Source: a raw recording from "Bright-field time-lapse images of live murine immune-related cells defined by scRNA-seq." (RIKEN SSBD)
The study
Single live mouse cells were filmed in bright field, then isolated by an automated cell picker and profiled by single-cell RNA sequencing, which gave each cell its type. One set covers three cell lines (T cell, leukemia, hematopoietic progenitor); the other covers primary blood CD4+ T, CD8+ T and B cells.

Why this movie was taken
It is one of many recordings in a collection pairing label-free movies with sequencing-defined cell types; it was not chosen for any event. This cell was assigned to the T cell line; the three lines were apparently imaged as a mixture (inferred from the file name). Greyscale transmitted light, Nikon Ti2-E inverted microscope, 20x objective, one focal plane. There is no reporter; brightness is optical contrast and depends on focus. 30 frames, 1 min apart, 0 to 29 min. The field is a 32 x 32 µm crop, enlarged 4x (bicubic) from 100 x 100 pixels, 0.08 µm per pixel as shown, so fine detail is limited. Contrast is fixed; no frames were dropped or averaged. The crop appears re-centred on the cell in each frame (inferred), so travel across the dish cannot be read. No treatment, stimulus or control is recorded; medium, temperature and substrate are unknown.

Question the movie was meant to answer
What do the outline, shape and internal texture of a single T-line cell look like over 29 min, and do they change?

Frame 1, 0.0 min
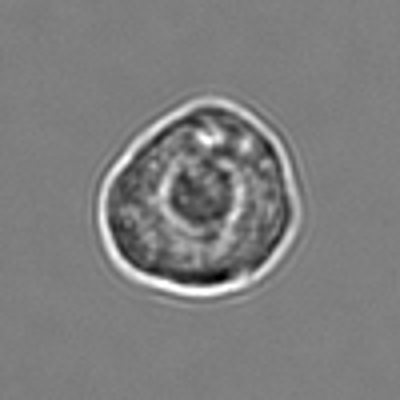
This is a single living mouse T-line cell, a lymphocyte that proliferates in culture. Its plasma membrane lies over a thin actomyosin cortex, whose tension rounds the cell; local changes in tension or actin assembly can produce corners, blebs or a leading edge. In other lymphocytes, polarisation gathers the centrosome, Golgi and vesicles on one side of the nucleus. With no stimulus recorded, the movie probes how much the cell reshapes its surface and rearranges its contents on its own over 29 min.

At the start the cell is about 15 to 16 µm across, much larger than a resting blood T cell, as expected of a growing, cycling line. Its continuous, sharp edge suggests an intact membrane, and the smooth but bluntly three-cornered outline suggests uneven cortical tension or weak attachment, without blebs, a lamellipodium or a cleavage furrow. The cytoplasm is granular, and a few highly refractile bodies, probably vesicles or lipid droplets, cluster between one corner and the central compartment. That compartment, about 6 µm wide and ringed by a bright border, could be the nucleus seen in part, a nuclear lobe or a large vacuole. As a sphere it would fill only about 6% of the cell, little for the whole nucleus of a cycling lymphocyte, and smaller ringed bodies, about 4 to 4.5 µm wide, lie off centre in two other T-line cells of the same collection. The cell looks alive and probably in interphase, mildly asymmetric but not clearly migrating.

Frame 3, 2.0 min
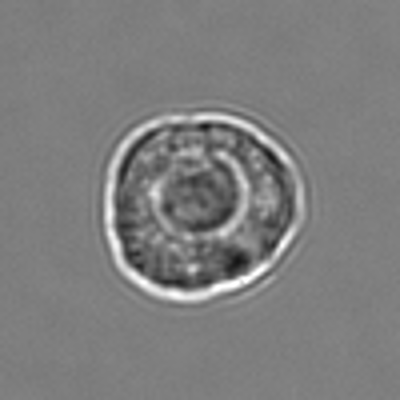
The cell is remodelling its cortex within a minute or two, without setting up a front and rear. The corner beside the refractile bodies broadens by 1 min and is nearly flat, with a shallow dent, by 2 min; a second corner rounds off while the third persists. The cell stays about 15 to 16 µm across, so this is redistribution of shape rather than swelling or shrinkage. Local shifts in actomyosin tension probably drive it, though a small roll of a loosely attached cell could contribute.

The refractile bodies form a tighter cluster at 1 min and are no longer distinct there at 2 min. They may have been transported or simply left the focal plane; the small bright granule now on the opposite side cannot be matched to them.

The central compartment now looks rounder and wider, about 7 µm. That favours a nucleus cut at a different level over a nucleolus, since true nuclear growth this fast is unlikely.

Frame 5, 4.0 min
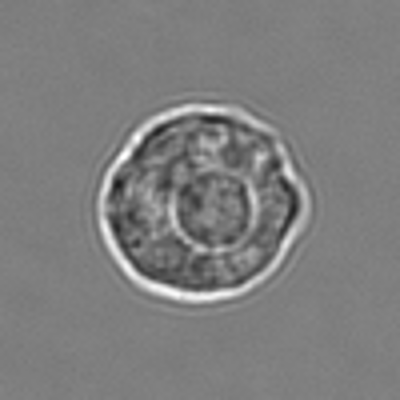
The cell keeps remodelling its cortex, and the deformation is now more local. By 3 min the last persistent corner has broadened into a rounded side while a different corner forms nearby. By 4 min that new corner has given way to a kinked edge, and a small bulge, a few micrometres wide and about 1 µm high, stands out between shallow indentations. The opposite side has rounded. The bulge could be a small bleb, pushed out by internal pressure where the cortex is weak, or a blunt actin-driven protrusion; without a membrane or actin marker and with 1 min sampling, these cannot be separated. Nothing yet shows a stable leading edge.

The central compartment keeps a nearly complete, rounded border and stays about 6.5 to 7 µm wide, but now sits about 1 µm off centre, toward the bulging side. A steady width with a moving centre suggests one rounded body carried by cytoplasmic flow or a slight turn of the cell. The bright granules beside it at 3 min are not distinct at 4 min, so the cytoplasm still cannot be tracked granule by granule.

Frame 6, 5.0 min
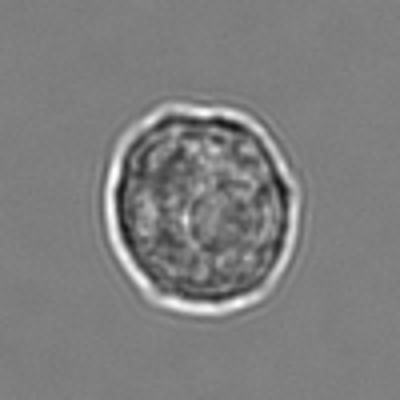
The cell has retracted most of its bulge within a minute and redistributed its cortex again. Only a slight kink remains where the bulge stood. The cell has narrowed along the bulge's axis, from about 17 to 15.5 µm, and lengthened across it, from about 16 to 17 µm, so its projected area hardly changes. Blunt corners now mark both ends of the new long axis. Such a short-lived bulge fits a small bleb pulled back by recruited actomyosin, as in other cells, but a failed actin protrusion or a roll of the cell would look similar. It argues against a front being established there.

The central compartment has lost its nearly complete border; a clear arc remains on the side away from the former bulge, with a fainter one possibly opposite. The outer rim and cytoplasmic texture changed at the same time, so the nucleus has probably tilted or shifted in depth. This one frame is not evidence of nuclear envelope breakdown.

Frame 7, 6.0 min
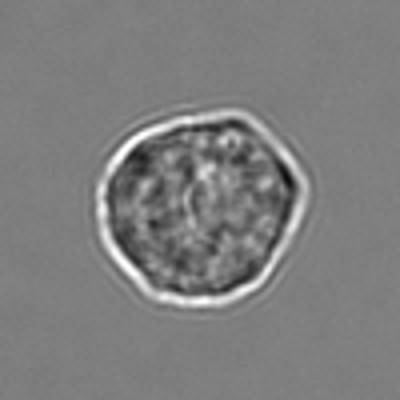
The cell pushes out again at the site of its earlier bulge, this time as a blunt, broad-based corner with nearly straight flanks. It has lengthened along that axis from about 15.5 to 17 µm and shortened across it from about 17 to 16 µm, largely reversing the previous minute's change without clear swelling. A second corner has formed nearby, while the corner at one end of the former long axis has flattened. Two protrusions at one place suggest a locally weak cortex or repeated actin assembly, though a cell rocking on its substrate could present the same corner twice. The recurrence weakens my earlier argument against a front there, but a stable one is still not shown.

The central compartment keeps only a short arc, about 3 µm long, on the side away from the corner. Granules have also changed throughout the cytoplasm, so tilt or a shift in depth remains likelier than envelope breakdown.

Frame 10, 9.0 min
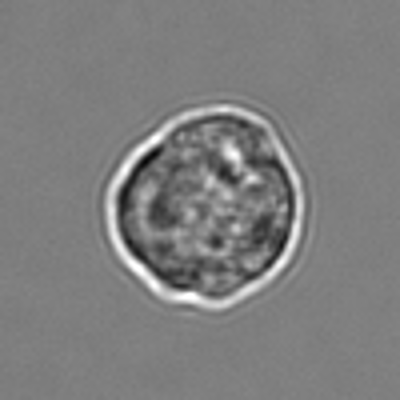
The cell withdraws its repeated corner and cinches its surface elsewhere, so that site has still not become a lasting front. The corner is flattened by 7 min and broadly rounded at 8 min. By 9 min the cell is about 16 µm across both ways, with shallow dents on two flanks and a sharper notch on a third side. Shifting actomyosin tension fits best. The dents do not pair into a furrow, so division is not indicated.

The clearer interior at 7 min shows a curved bright line about 5 µm long, and its curve fits the wall of a body about 6 µm wide, centred 2 to 3 µm off the cell's middle. That is the size of the earlier ringed compartment, on the side toward which it was already moving at 4 and 5 min. The persistent arc is therefore most simply the inner wall of that same compartment, now off centre. A less distinct rounded area on the other side of the line leaves a second nuclear lobe or another body possible. The line is shorter at 8 min and lost at 9 min, probably through tilt or focus.

Refractile bodies reappear near one end of this boundary at 7 and 9 min, but cannot be confirmed as the original cluster.

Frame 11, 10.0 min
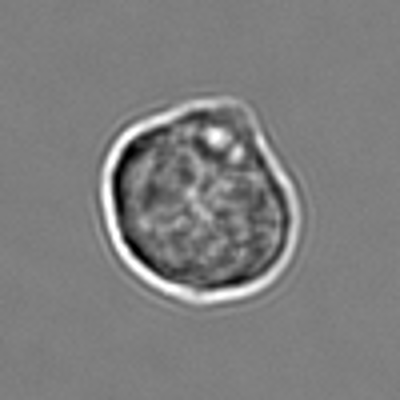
The cell concentrates its deformation into one blunt protrusion, about 3 to 4 µm wide, while smoothing most of its surface. The 9 min notch relaxes to a faint point and the flank dents largely fill out, but one side of the protrusion is drawn in to a shallow concavity. The cell stays about 16 µm across, so cortical tension and contents have probably been redistributed without swelling. The protrusion's fainter rim suggests a thinner or slightly defocused edge; a bleb, an actin-driven bump or a small roll all remain possible.

Two refractile bodies, about 1 to 1.5 µm across, sit just inside its base. They are probably the 9 min pair: their spacing is similar, just over 2 µm, and relative to the cell both have shifted by about 1.5 µm toward the protrusion. A corner beside such bodies, as at the start, hints at polarity. In migrating lymphocytes, vesicles and Golgi often lie toward the rear uropod, but neither identity nor direction is shown here.

A faint line, about 3 µm long, reappears centrally. It is nearly straight and too short to show whether it is the compartment's wall or a nuclear fold.

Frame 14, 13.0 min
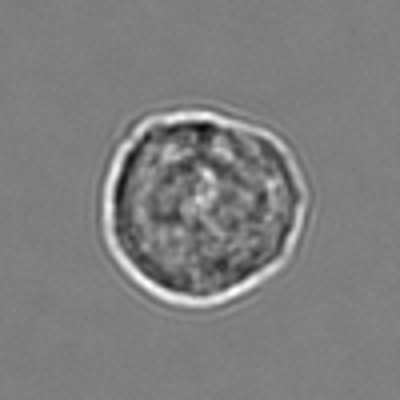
The cell pulls in its protrusion within a minute and shifts the deformation to a neighbouring flank, so this bump was no more lasting than the earlier ones. By 11 min its site is a broad shoulder. A blunt corner forms about a quarter of the way around the cell by 12 min and is reduced to a small point at 13 min, beside a flattened flank, while a slight notch appears on the opposite upper side. The cell remains about 16 µm across, which still fits shifting cortical tension without swelling.

One refractile body stays near the old protrusion through 12 min, shifting by less than 1 µm per minute and keeping about 2.5 µm beneath the surface as the protrusion retracts, then dims to a diffuse patch by 13 min; its partner is already indistinct at 11 min. Defocus is likelier than loss. The corner formed without that body moving into it, which weakens the hint of polarity, although a smaller bright spot lies just inside the new corner at 12 min and could be another granule or an edge effect.

A broken central line, about 5 µm long, is clearer at 13 min, but it is too irregular to identify as a nuclear fold or a compartment wall.

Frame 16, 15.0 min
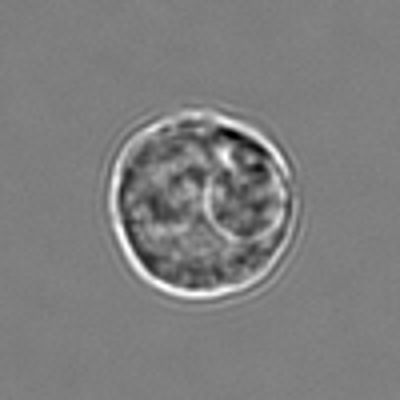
The cell rounds up as its cortex evens out. A shallow dent and blunt corner still mark one flank at 14 min, but by 15 min the outline is nearly circular. It now measures about 15 µm across, against 16 µm at 13 min. Rounding from a slightly flatter shape would shrink the projected area without volume loss, but the thinner rim suggests a focus change contributes.

A rounded compartment, about 6 µm wide, comes into view at 14 min and lies about 1 µm closer to the cell edge by 15 min, with a clear arc on its inner and lower sides and an indistinct upper border. Its size and its side of the cell match the off-centre compartment inferred from the arc at 7 min, so it is probably the same body back in focus. Its textured interior fits a nucleus or nuclear lobe, although cytoplasm above or below a vacuole could add texture. A fainter patch beside it leaves a second lobe possible.

A refractile body sits against its upper border, within about 1 µm of where one lay at 12 min, so it may be the same body, though it was not visible in between.

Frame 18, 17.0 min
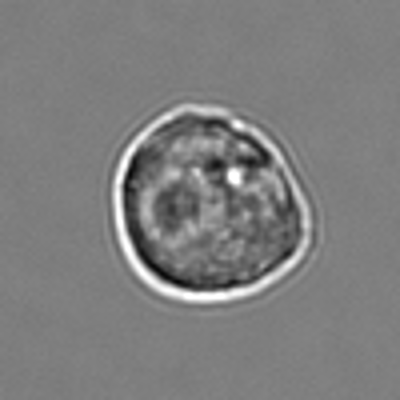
The cell's rounding does not last: its cortex yields at two places within a minute. At 16 min low bulges with faint rims stand out at the top and on the lower right flank. By 17 min the upper one has sharpened into a small corner, while the lower one has grown into a broad, blunt corner with a flattened flank above it. The pale bulges fit small blebs or weak actin-driven bumps. The cell is again nearly 16 µm across, although the thicker rim suggests focus contributes to this regain.

A refractile body, just over 1 µm wide, can now be followed through all three frames. It moves inward by nearly 2 µm, which could reflect transport or the cell turning.

At 16 min two rounded compartments flank a short line, about 2 µm long; by 17 min the left one is a nearly complete pale ring about 5 µm wide, while the right one has lost its clear border. A second ringed body beside the 6 µm one is therefore better supported. The two could be lobes of one nucleus, two nuclei, or a nucleus beside a vacuole.

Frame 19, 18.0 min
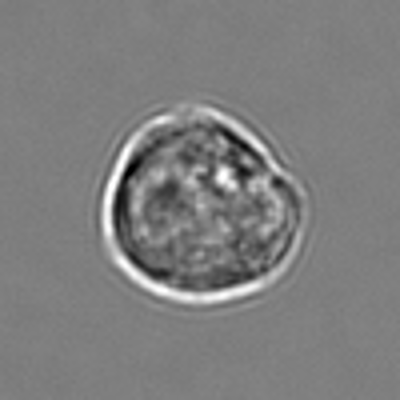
The cell turns its blunt corner into a broad, rounded bulge, so the cortex keeps yielding on the same side instead of recovering at once. The bulge spans roughly 7 to 8 µm of the margin and begins at a fresh, sharp dent where it meets the flattened flank. Its rim is faint, and the granular cytoplasm stops about 1 to 1.5 µm short of it, leaving a smoother border zone with a thin inner line. An organelle-poor margin fits a bleb, in which membrane lifts off the cortex and fluid enters first, but a thin actin-rich protrusion or a defocused edge could look the same. The upper corner has blunted and its rim has also faded. The cell is only slightly wider, just over 16 µm, with no clear swelling.

The refractile body hardly moves relative to the cell, so its inward shift has paused. It now appears double, either a second vesicle or a focus effect.

The left compartment is less distinct but stays in place and keeps its width of about 5 µm, so it is a lasting body rather than a chance pattern of granules. The overall granule pattern also carries over from the previous minute, which argues against a large roll while the bulge grew.

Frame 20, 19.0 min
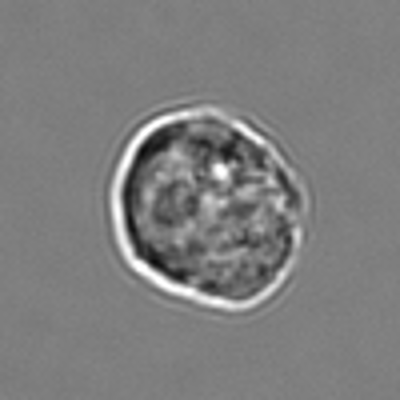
The cell draws most of its broad bulge back within a minute, so the cortex has recovered there and this side has not become a lasting front. The sharp dent above the bulge fills out. The lower part of that flank regains a distinct rim, leaving a smaller, faint-rimmed swelling that ends at a slight nick. The smooth border zone has largely gone, with granular cytoplasm now close to the edge. A bleb recaptured by rebuilt actomyosin cortex would do this, but retraction of a thin actin protrusion or a turn of the cell remains possible.

The lower left flank flattens between two new blunt corners, and the cell becomes clearly elongated, about 16.5 µm along the flattened flank by 14.5 µm across it, with almost no change in projected area. Tension has probably shifted there.

The refractile body persists but looks single again, so its doubling was probably a focus effect. The left compartment shows a darker round patch inside a broken pale border about 4.5 µm wide. It lies where the pale ring lay at 17 and 18 min and is nearly the same size, so it is probably the same body, which could be a nuclear lobe or a vacuole.

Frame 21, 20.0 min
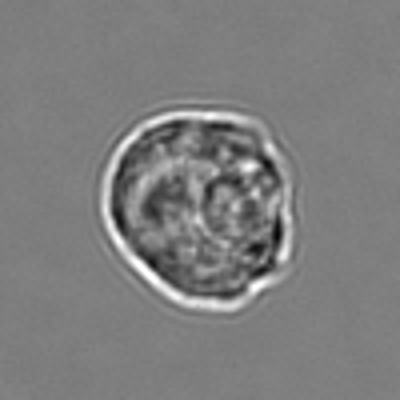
The cell finishes withdrawing its bulge and pulls the same side further in, so the cortex there has gone from yielding to contracting within about two minutes. The faint swelling is now a flattened flank, with a slight dent above it and a sharper notch below, beside a small pointed corner. The cell narrows slightly to about 15 µm and stays about 16 µm the other way. Local actomyosin contraction fits best, though a turn could contribute. Both dents lie on one side, so they do not form a division furrow.

The two rounded compartments are visible side by side, each about 5 µm wide or slightly more, divided by a curved pale band. The left one has kept its place and width since 16 min, so there are probably two separate bordered bodies or lobes here; two nuclei or a nucleus beside a vacuole remain possible.

A refractile body lies 2 to 3 µm nearer the contracted flank, with smaller ones around it. If it is the same body, its inward movement has reversed, through transport or cell turning.

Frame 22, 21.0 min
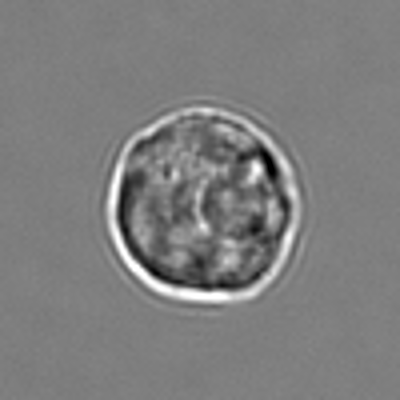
The cell relaxes its contracted flank within a minute and rounds up again, so that inward pull was as brief as the bulge before it. The sharp notch and pointed corner there fill out to a smooth curve, with only a slight kink higher up, while a new shallow dent appears on the upper left side. The cell stays about 15 to 15.5 µm across, which fits local release of actomyosin tension without swelling.

The refractile body stays within about 1 µm of its earlier place beneath this flank, although its shape changes. The curved line between the compartments also remains, about 4 µm long. These steady landmarks make a large roll less likely and favour real cortical remodelling, though a small tilt is possible.

The line still curves around the right compartment, while the left one has lost its pale outer arc. It could be a nuclear fold or simply the right compartment's wall, so lobing remains unproven.

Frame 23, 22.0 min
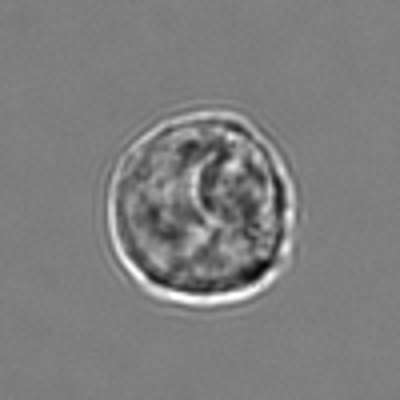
The cell keeps its rounded shape as its cortex evens out further, with only minor local yielding. The upper left dent fills out, leaving a slight flattening on the upper right and a faint, interrupted rim at a small kink on the lower right. The cell measures about 15 by 15.5 µm, so there is no clear change in size. The thinner rim along the upper side and the changed texture suggest a small focus or tilt change.

The curved line lengthens from about 4 to 7 µm and wraps further around the right compartment, whose far side now has a thin border near the cell edge. The compartment is about 6 µm wide and mottled inside, like a nucleus or nuclear lobe. The left compartment still lacks a border of its own, so this frame favours the line being the right compartment's wall over a fold between two lobes.

The refractile body is no longer distinct beneath its flank, probably through defocus or movement, which weakens its use as a steady landmark.

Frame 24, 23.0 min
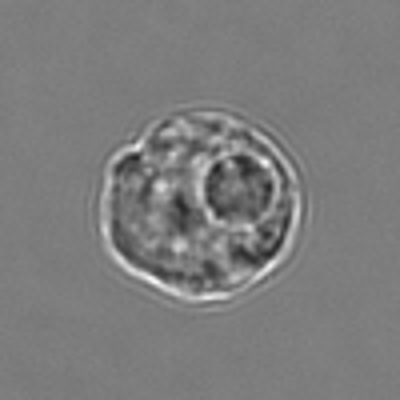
The cell breaks its brief rounding by pinching its cortex at one point. A sharp notch forms on the upper left, near the site of the 21 min dent, with a rounded shoulder above it and a flattened flank on the lower left. The cell widens from about 15 to nearly 16 µm but stays just over 15 µm the other way. Local actomyosin contraction with yielding beside it fits best. The rim has thinned around well over half of the cell, probably through focus, so the shoulder's faint edge is not by itself a sign of a weak cortex there. Granules reach close to the shoulder's edge, so it does not look like a fresh, organelle-poor bleb. No matching notch lies opposite, so this is not a division furrow.

The right compartment now has a nearly complete border, about 6 µm across, around a mottled interior, centred about 3 µm off the cell's middle. The curved line was therefore this compartment's wall. The sharper border probably comes from the same focus change. A nucleus or nuclear lobe fits, but its small size for a cycling lymphocyte keeps a large vacuole possible. Refractile bodies on the left cannot be matched to earlier ones.

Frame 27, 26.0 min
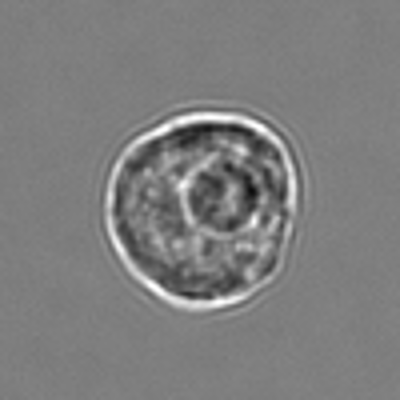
The cell keeps moving its cortical deformation around the surface, then largely rounds up by 26 min. The upper left notch flattens by 24 min, while a sharp infold appears at the top, with a bright line about 3 µm long running in from it to the central compartment. Local actomyosin contraction probably folds the surface there, and it has relaxed by 25 min. The right flank then looks ragged and faint-rimmed, which fits small blebs, ruffles or a defocused edge. By 26 min most of its rim is restored, leaving a shallow dent. The cell measures about 15 by 15.5 µm, so lasting swelling is not indicated.

The mottled compartment stays about 6 to 6.5 µm wide throughout, shifting inward by only 1 to 1.5 µm. Its steadiness argues against a large roll and supports real surface remodelling. It also favours one rounded body, probably a nucleus or nuclear lobe, although a vacuole viewed through cytoplasm remains possible.

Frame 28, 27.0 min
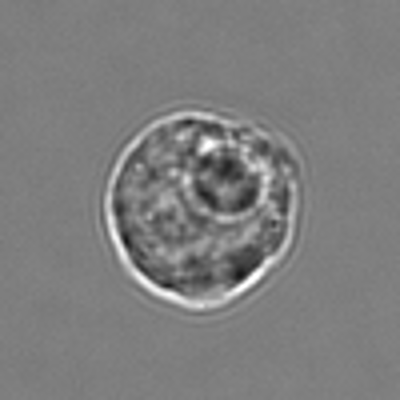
The cell breaks its rounding again, its cortex weakening or thinning on the upper right while the lower right flank tightens. The upper right rim, sharp a minute ago, is now faint and interrupted, with a slight dent beside a low bulge. Small blebs or actin ruffles fit, but a locally defocused edge would also look ragged. Below it, the earlier right-hand dent fills out, and the lower right flank straightens between a small kink and a blunt corner at the bottom. The cell stays about 15 by 15.5 µm, so tension has probably shifted without swelling.

The mottled compartment moves about 1 µm toward the yielding side but keeps its rounded border and width of about 6 to 6.5 µm. Cytoplasmic flow or a slight turn could carry it, and its persistence still favours a nucleus or nuclear lobe. A refractile body, just over 1 µm wide, now abuts its upper left border, with smaller granules along the upper right. This could be vesicles gathering around a nucleus, or bodies coming into focus.

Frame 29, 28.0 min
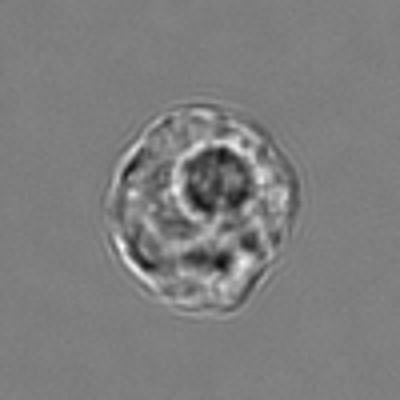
The cell keeps deforming, now at several places at once. Its lower right flank, straight a minute ago, is drawn in beside a clearer corner, while the bottom forms a broad, low, faint-rimmed bulge. The left side also bows out gently between two straighter stretches of margin. The cell lengthens from just under 16 to about 16.5 µm but stays about 15 µm across. Shifting actomyosin tension with small blebs or blunt protrusions fits, but the rim has faded around most of the cell, so a focus change probably exaggerates this. No paired furrow suggests division.

The mottled compartment moves back by less than 1 µm, keeping its width near 6.5 µm and a nearly complete border, so a large roll is unlikely. The refractile body at its upper left is no longer distinct, which weakens the idea that vesicles were gathering there. A pale arc now curves below and left of the compartment. It could bound a second nuclear lobe or a larger nucleus, or be aligned cytoplasm, so calling the compartment the whole nucleus remains uncertain.

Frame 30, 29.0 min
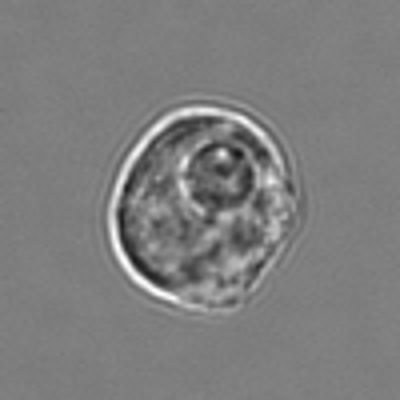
The cell ends the movie with its deformation confined to one side. Its upper and left margins have evened into a smooth curve with a thick, continuous rim, while the right and lower margins stay faint-rimmed around a straight flank about 6 µm long. Cortical tension has probably evened out on one side and stayed irregular on the other, though the returning rim also suggests a focus change. The cell remains about 15 by 16.5 µm.

The mottled compartment stays close to its place, about 6 to 6.5 µm wide. A bright granule, about 1 µm across, now shows within its outline beside a darker spot; it could be nuclear material or an overlying vesicle. The pale arc below is gone, which weakens the case for a second lobe here, and the compartment's identity remains unproven.

Over 29 min, this T-line cell repeatedly reshaped its surface without showing lasting swelling, division or a stable front. Its deformations were low and broad and turned over within a minute or two. Another T-line cell of the same collection puts out ballooning and flap-like protrusions several micrometres long, which this cell never did. Local changes in cortical tension with small, shallow blebs or actin bumps remain the likeliest cause, but the mechanism is inferred.

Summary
This T-line cell behaves as a membrane over a contractile actomyosin cortex, which probably rounds the cell by tension and lets it yield where locally weak. From a blunt three-cornered shape at 0 min, the cell repeatedly pushed out and withdrew parts of its surface. A small bulge at 4 min retracted by 5 min and a corner returned there at 6 min; another blunt protrusion appeared at 10 min and was a shoulder by 11 min. The cell nearly rounded at 15 min, then formed its broadest bulge at 18 min, which was mostly withdrawn at 19 min, as the cell elongated, and replaced by an indented flank at 20 min. It rounded again at 21 to 22 min, notched at 23 min and infolded at 24 min. It ended with one smooth side and one irregular side. It stayed about 14 to 17 µm across, without lasting swelling, division or a stable front. Inside, granules came and went. A ringed compartment about 6 to 7 µm wide, central at first, lay on one side of the cell whenever it could be seen from 5 min on, and most clearly from 21 to 29 min. A second, about 5 µm wide, kept its place on the other side from 16 to 20 min.

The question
The movie answers the question partly. The outline clearly changes: the cell is roundish but bluntly cornered at 0 min, dented at 9 min, bulging at 18 min, nearly circular at 15 and 21 min and one-sided at 29 min. The pattern of corners and dents is only weakly kept from one minute to the next and is essentially lost after two. Projected area varies by only a few percent around its mean, apart from brief dips when the cell rounds or the rim fades, and the outer edge looks intact apart from faint-rimmed stretches. The cytoplasm stays granular; its pattern partly carries over between some neighbouring frames, best from 17 to 18 min, and is lost between others. That internal change is harder to read, because one focal plane cannot separate organelle movement from tilt or defocus, and re-centring hides migration. The rim fades around much of the cell at 23 to 24 and 28 min, so focus shapes the late frames. The compartment's steady place from 21 to 29 min makes a large roll unlikely late on, so surface remodelling is best supported there. Other T-line cells in the collection differ: one shows similar low corners and dents, while another extends ballooning and flap-like protrusions. This cell is therefore one case within a varied line.

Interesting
1. The cell contains a ringed compartment of nearly constant size that moves from the middle to one side within about 5 min. It may be a nucleus or lobe, with the second ring as another lobe, but as a sphere it would fill only about 6% of the cell, and smaller ringed bodies in other T-line cells of the collection make a vacuole a real alternative. I am fairly confident that it is a single recurring body and unsure of its identity. A DNA dye, a lamin reporter, an endolysosomal dye and z-stacks would test it.

2. The cell's protrusions mostly fade within one or two minutes, but they do not wander evenly. The right side, which carries the ringed compartment from 5 min on, moves about one and a half times as much per minute as the left side and has a faint rim far more often. That could be a weak, lasting polarity, or tilt and uneven optics. I am fairly sure of the turnover, unsure of the mechanism and doubtful about polarity. In other cells blebs grow within tens of seconds [PMC9337749], so 1 min sampling would miss their growth. Faster imaging of membrane and actin, with myosin inhibition, would help; Arp2/3 inhibition needs care, because lowering Arp3 itself triggers blebbing in primary T cells [PMC7028084].

3. Refractile bodies lie beside a corner at 0 and 10 min and near the bulging side at 18 min, and the brightest one sits in the same upper right quarter of the cell in most frames where one is distinct up to 21 min. They could mark an organelle-rich pole. Confidence is low to moderate for the position and low for identity. Lipid, lysosome and centrosome markers would test it.

